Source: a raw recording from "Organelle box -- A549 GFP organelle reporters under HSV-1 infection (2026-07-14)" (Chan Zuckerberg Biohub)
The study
Live human lung adenocarcinoma A549 cells, each well carrying one GFP-tagged organelle marker, are left uninfected or infected with mCherry-tagged herpes simplex virus 1 at MOI 3, and imaged on a spinning-disk confocal every 3 h.

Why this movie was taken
It is an uninfected control field, one of 17 for this marker (32 infected fields were also filmed). Nobody chose it for what it shows. Four panels show one field: top left, GFP-tagged ATP1B3, a plasma membrane marker; top right, label-free phase, one plane; bottom left, the virus's mCherry channel, one plane (no virus was added here); bottom right, Hoechst (DNA), one plane. Seven frames: 0, 3, 6, 9, 12, 15 and 18 h, timed from virus addition to the infected wells. 0.351 µm per pixel. GFP is a maximum projection that may not span the full cell depth. Fluorescence is reduced in size and shown at gamma 0.7 with fixed contrast; the brightest parts can saturate. Bleaching, drift and focus are uncorrected. Cells can move, divide or detach unseen between frames.

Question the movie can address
Without virus, do the ATP1B3 signal, cell shape and arrangement, and nuclei change or stay the same over 18 h, as a baseline for the infected fields?

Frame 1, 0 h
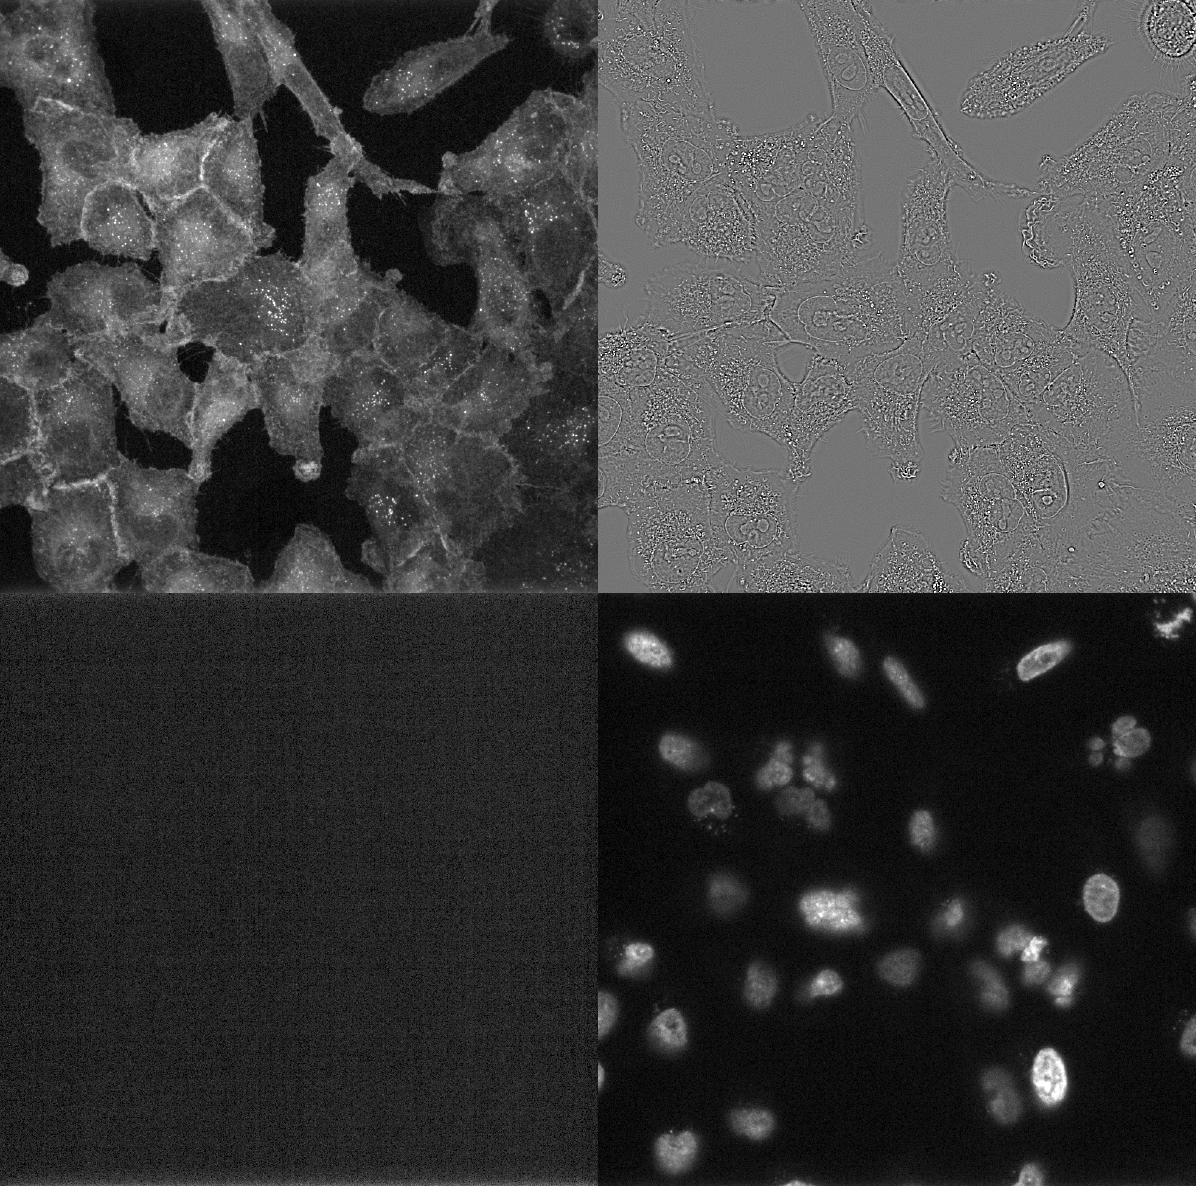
These A549 cells, an epithelial line from a lung adenocarcinoma, carry GFP on ATP1B3, the β3 subunit of the Na⁺/K⁺-ATPase. From other work, β subunits help fold the catalytic α subunit and carry it to the surface, where the pump exports three Na⁺ for two K⁺ per ATP, sustaining ion gradients and cell volume. No virus was added, so this field tests what growth, crowding and repeated imaging alone do to the marker, cell shape and nuclei.

At the start the cells form a spread, incomplete sheet, with flat polygonal cells in contact, bare gaps between groups and a few elongated cells at the edges. ATP1B3 outlines the cells and their fine edge protrusions, and is strongest along some cell–cell borders, where two membranes meet and stand upright. Scattered puncta are probably endosomes, lysosomes or secretory carriers, and levels vary between cells.

The population is proliferating: a rounded cell at the upper right edge holds compact, irregular chromatin, most likely in mitosis. Several other nuclei are lobed or accompanied by small DNA bodies, suggesting earlier faulty divisions, so irregular nuclei already exist without virus. The mCherry channel shows only background, as expected.

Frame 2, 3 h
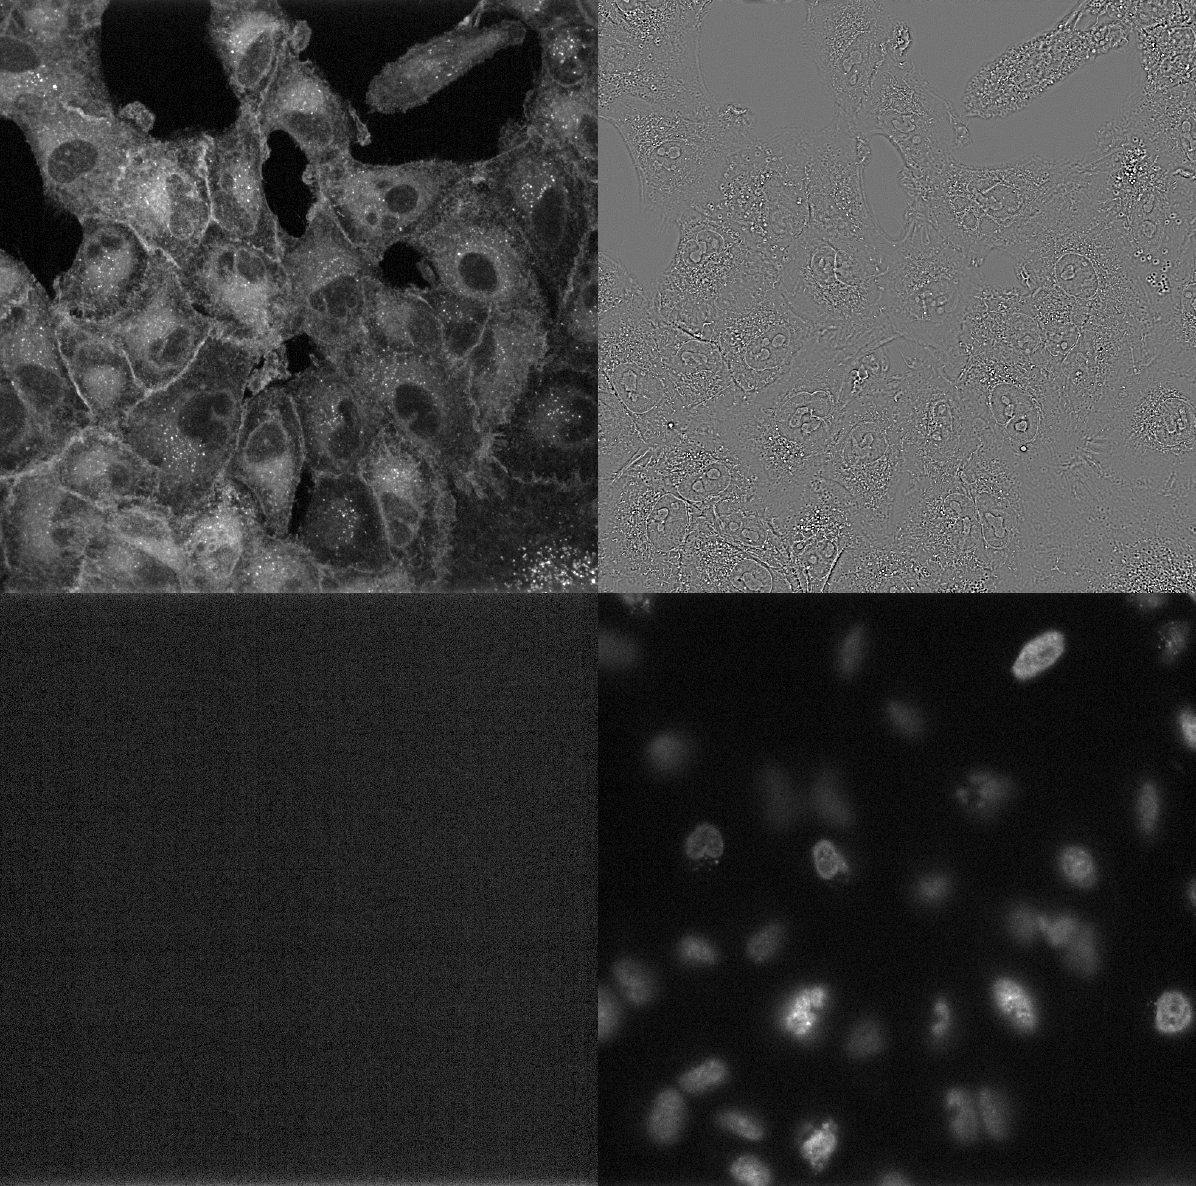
The cells have spread and moved into about two-fifths of the bare space, which has fallen from roughly 24% to 14% of the field, so the open patchwork is joining into a more continuous sheet. The large gap between the lower cells has closed, leaving only small holes, and the narrow cells reaching across the upper gap are now broader, but wide gaps remain at the upper and left margins. Nuclei are not obviously more numerous, so actin-driven spreading and migration probably explain most of this. A cell with several nuclear lobes may have crawled some 50 µm from the right-hand group into one gap, although some cells may have entered from outside the field.

ATP1B3 still marks borders as strongly as at 0 h, with new contacts lined by thin, straight seams, while frilled edges remain at the sheet margin. Nuclei now stand out as voids beside a perinuclear haze, probably ER and Golgi carrying newly made subunit. Flatter cells could expose this, but the blurred, dimmer Hoechst suggests a focus change contributes, so it is not clear evidence of redistribution.

Lobed nuclei and small extra nuclear bodies persist. The rounded, probably mitotic cell is no longer recognisable; its outcome was not captured. mCherry remains at background.

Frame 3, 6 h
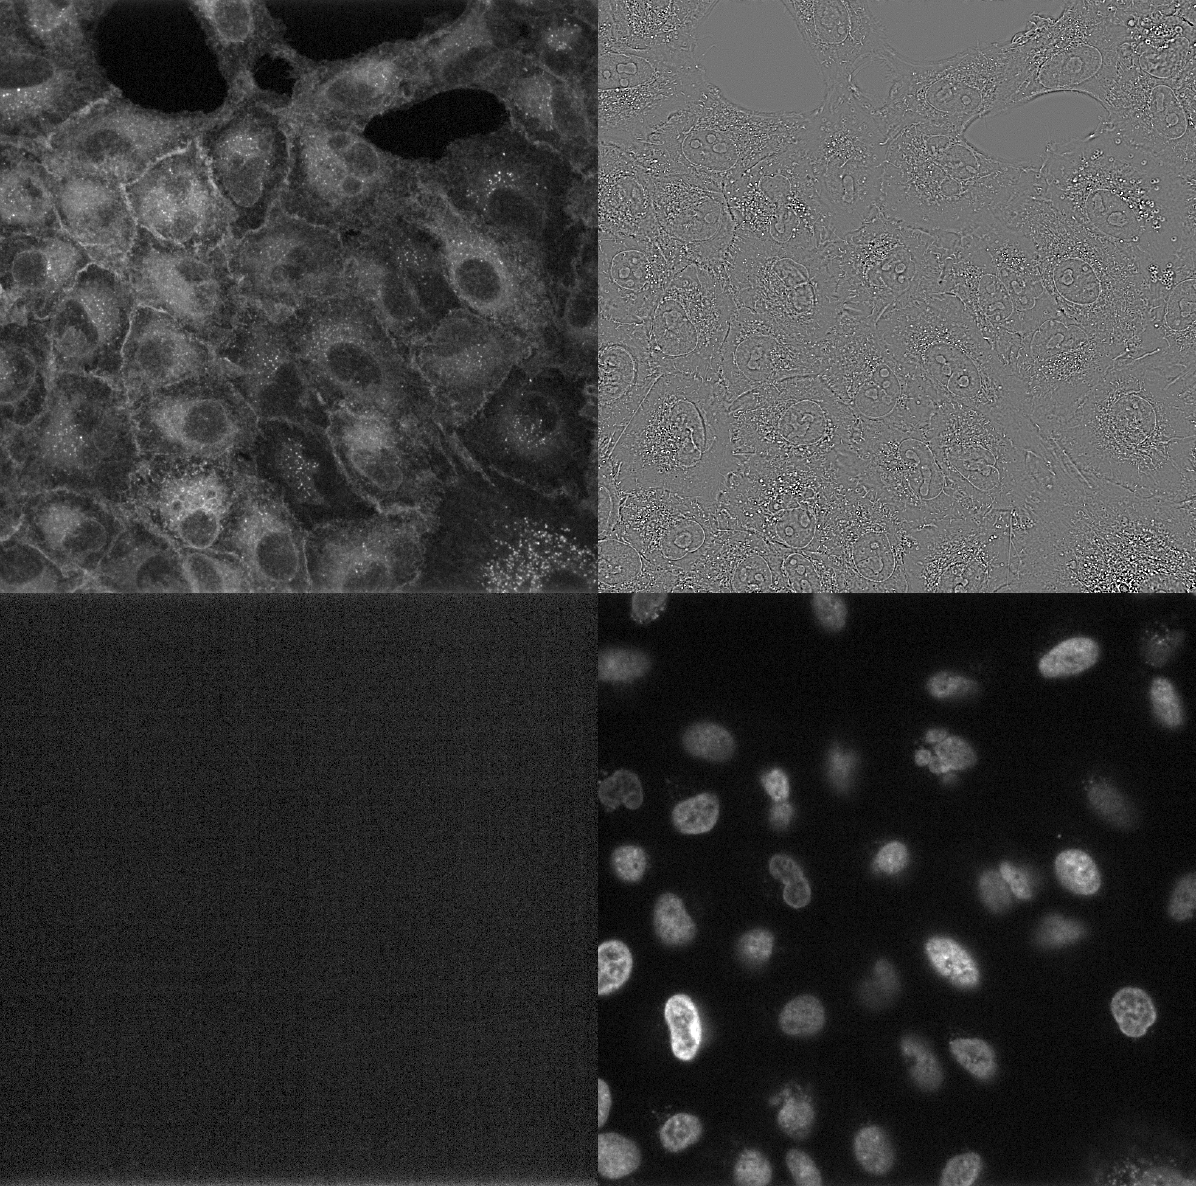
The cells have nearly sealed the sheet: the interior holes and the left-hand gap are gone, and only the upper openings remain. The isolated elongated cell has spread and joined its neighbours, so it now bridges the upper gap. Protrusion followed by adhesion probably drives this closure; the smooth, concave rims of the remaining openings suggest contractile actin under tension, though actin is not labelled.

ATP1B3 still lines the contacts, but several strong seams have become thinner or weaker as cells rearranged. The signal is also somewhat dimmer, which flattening, bleaching or focus could each explain. The perinuclear haze persists although Hoechst is sharp again, so focus alone is a weaker explanation for it than at 3 h. Puncta remain conspicuous in the large, otherwise dim corner cell.

More nuclei are recognisable, but refocusing and cell entry prevent reading this as division, and no clear mitosis is visible. One cell keeps its multilobed nucleus, so this abnormality is stable without virus. mCherry stays at background.

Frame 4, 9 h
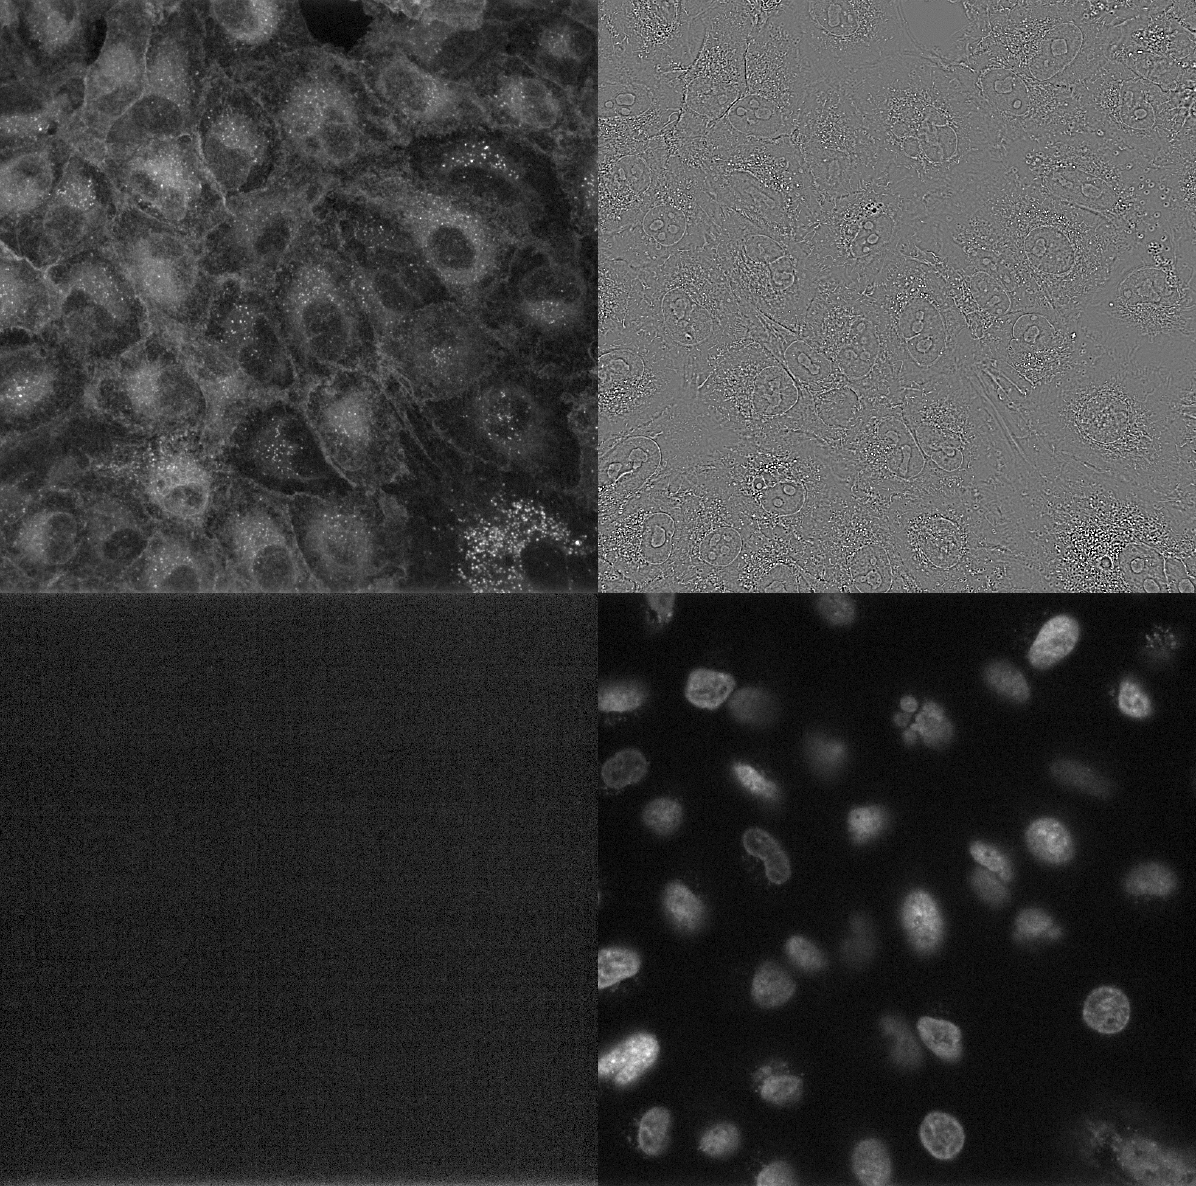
The cells have almost finished sealing the sheet, with bare space down from about 7% to 1% of the field. They have covered the oval opening and the small one beside it, and have shrunk the two openings nearest the top margin to one small hole and a sliver. Cells bordering the former left gap have moved into it and stretched, and a nucleus now sits close beside another there. Migration and spreading probably account for this, with no clear mitotic figure. Motility continues inside the sheet too, since the brightest lower-left nucleus has shifted outward with its cell.

ATP1B3 now marks many borders as finer, less regular lines, about a quarter weaker than at 6 h, with long parallel edges where cells probably overlap. Perinuclear haze and puncta have not brightened; they stand out because the borders have faded. The field's total signal is unchanged, so bleaching is a poor explanation; thinner, flatter cells sharing the marker over more area fit better, with focus or internalisation still possible. The corner cell has moved further into view, its puncta clustered around its nucleus. Fine Hoechst grains in the same area suggest lysosomal dye or autofluorescence, unlike the larger lobes of the multilobed nucleus.

The multilobed nucleus persists; mCherry remains at background.

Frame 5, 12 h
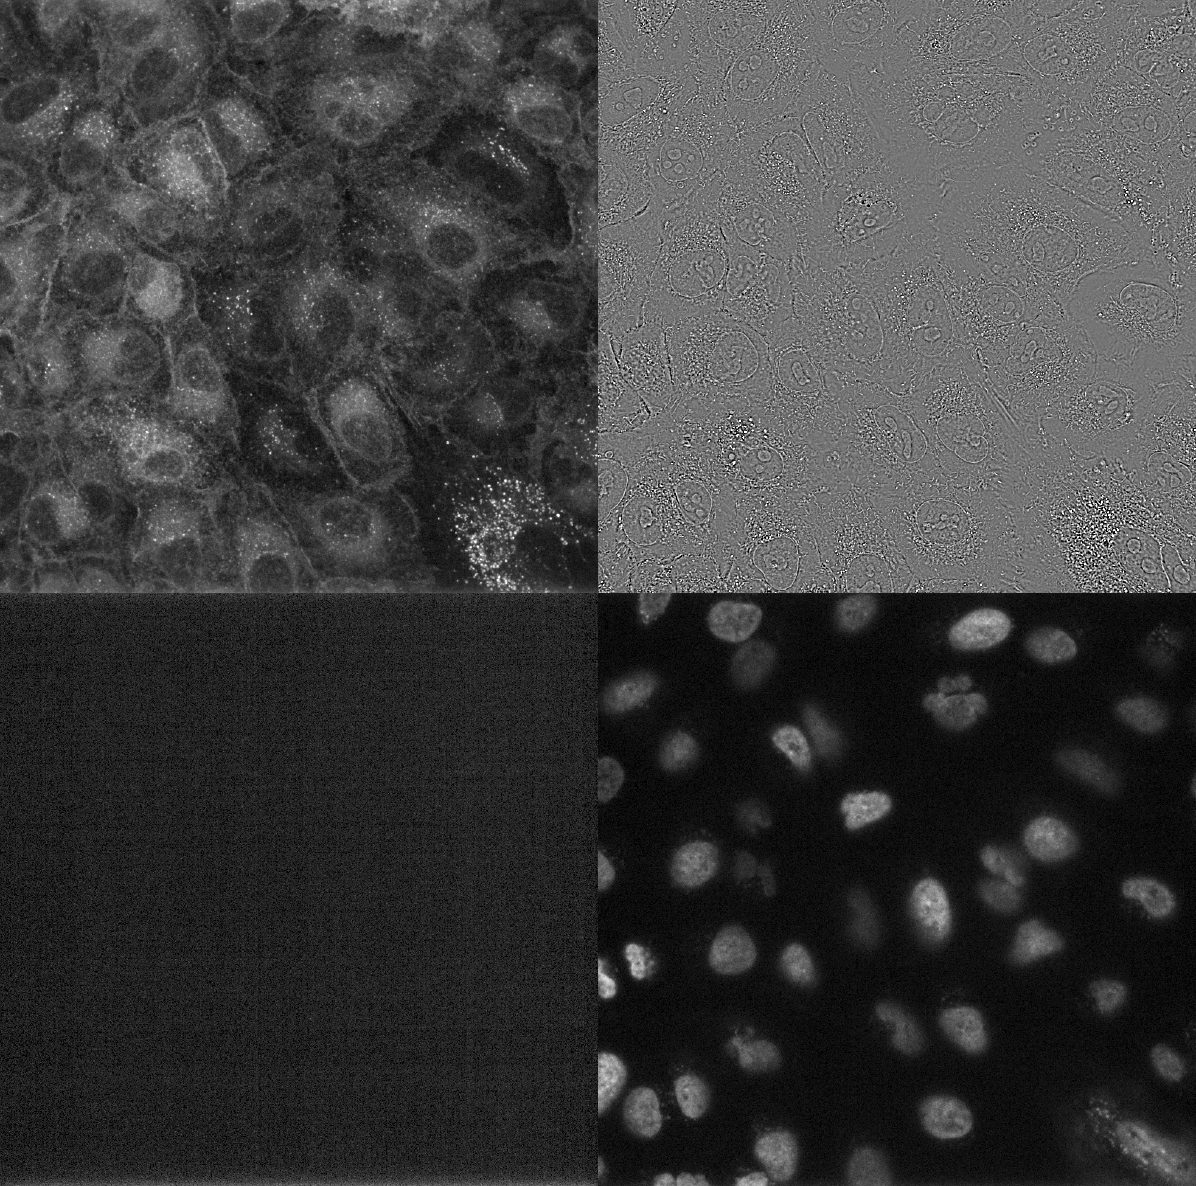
The cells have completed the sheet: spreading neighbours have covered the small hole at the top edge and the upper-left sliver. Proliferation is now probably adding cells as well as spreading. Two small, bright, lobed nuclei lie side by side at the left edge, where one larger nucleus sat at 9 h, as expected of daughters soon after mitosis. Near the punctate corner cell, one large round nucleus has given way to two smaller, separated ones of nearly equal size and Hoechst content, probably another pair. Neither division was seen, and migration into the field remains possible.

ATP1B3 keeps its mixed pattern of thin borders, perinuclear haze and puncta. Some cells, such as one in the lower centre, are still clearly outlined, so the pump subunit has not generally left the surface.

The multilobed nucleus persists, its lobes rearranged. Left of centre, a bean-shaped nucleus is replaced by faint, irregular bodies, and they lie in a cell that is now compact, with a bright ATP1B3 mass beside them. The cell has probably drawn in and thickened, which could carry its nucleus partly out of the Hoechst plane; nuclear lobulation or early stress are alternatives. mCherry remains at background.

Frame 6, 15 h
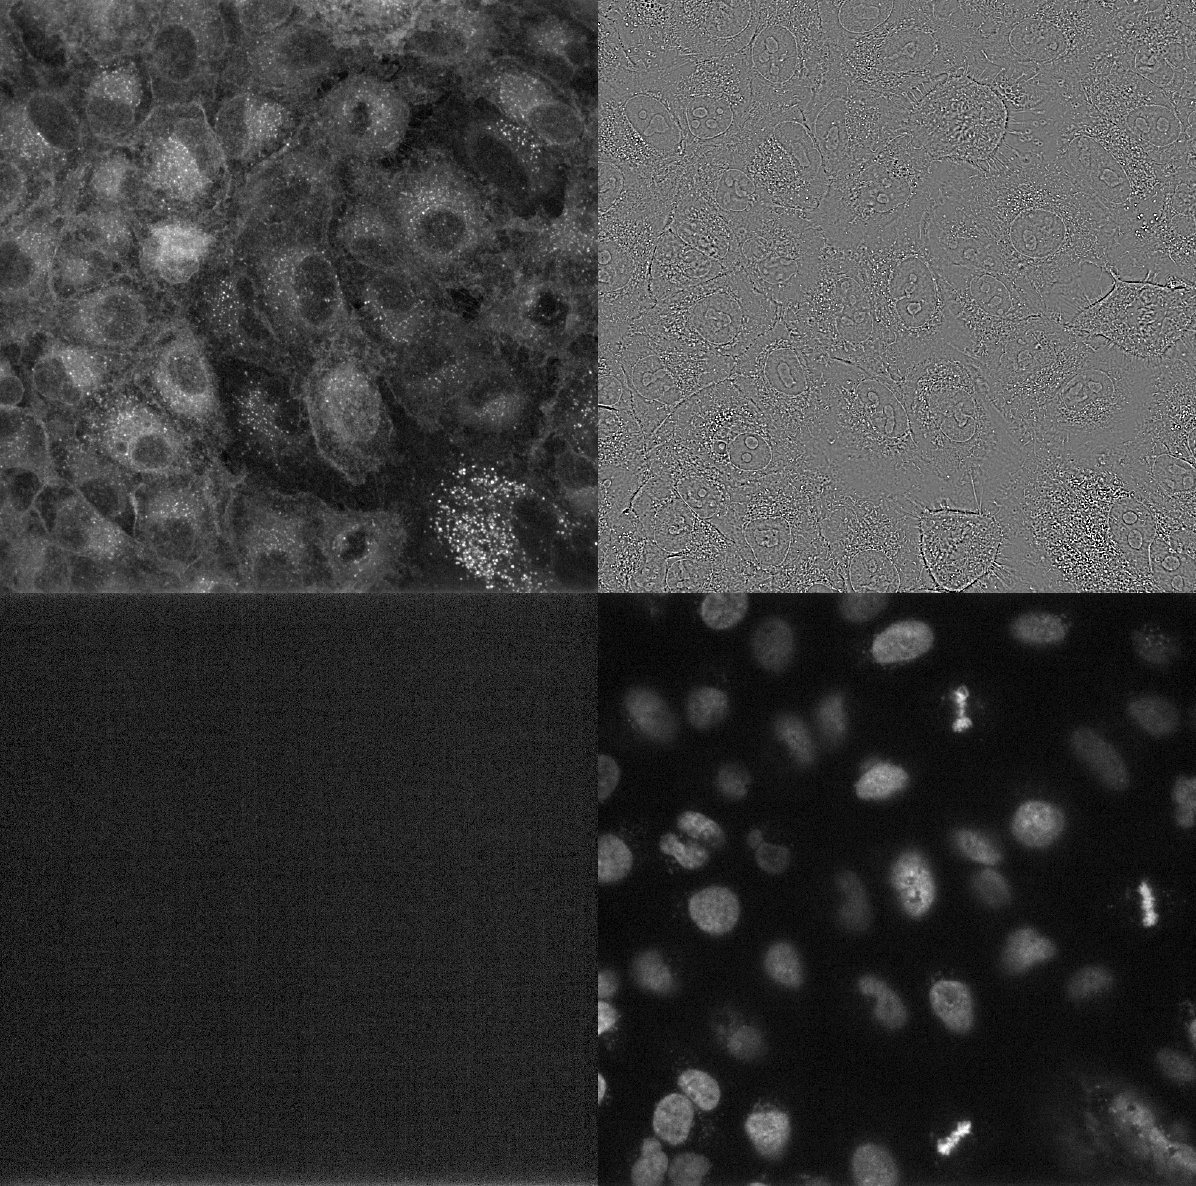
The population is dividing openly now: three cells are in mitosis. Each has drawn in its margins, leaving probable retraction fibres in phase, and ATP1B3 signal surrounds a dark space where the condensed chromosomes lie. The right-hand and lower cells had interphase nuclei at 12 h and now hold narrow chromatin plates about 17 µm long, best read as metaphase seen edge-on. The upper one occupies the position of the multilobed nucleus, so that abnormality probably did not block mitotic entry. Its chromatin is equally long, with two dense ends joined by a thinner middle: probably an uneven plate or a ring of chromosomes seen side-on. Anaphase with a bridge is less likely, because the cell is still round and each end mass is much narrower than a plate.

At the left edge, one bright, lobed nucleus is replaced by a larger, dimmer one, supporting post-mitotic decondensation; its partner is cut by the edge. A close new pair left of centre probably replaces one round nucleus. The faint bodies nearby now form a rounded nucleus with a small satellite, making fragmentation less likely; their compact cell holds the brightest ATP1B3 mass in the field.

Elsewhere, ATP1B3 keeps its borders, haze and puncta. The sheet stays essentially closed, but narrow slits crossed by ATP1B3-lined strands open beside the upper and right-hand mitotic cells, where rounding pulls them from their neighbours. Rounding, small gaps and condensed chromatin are therefore normal in this baseline. mCherry remains at background.

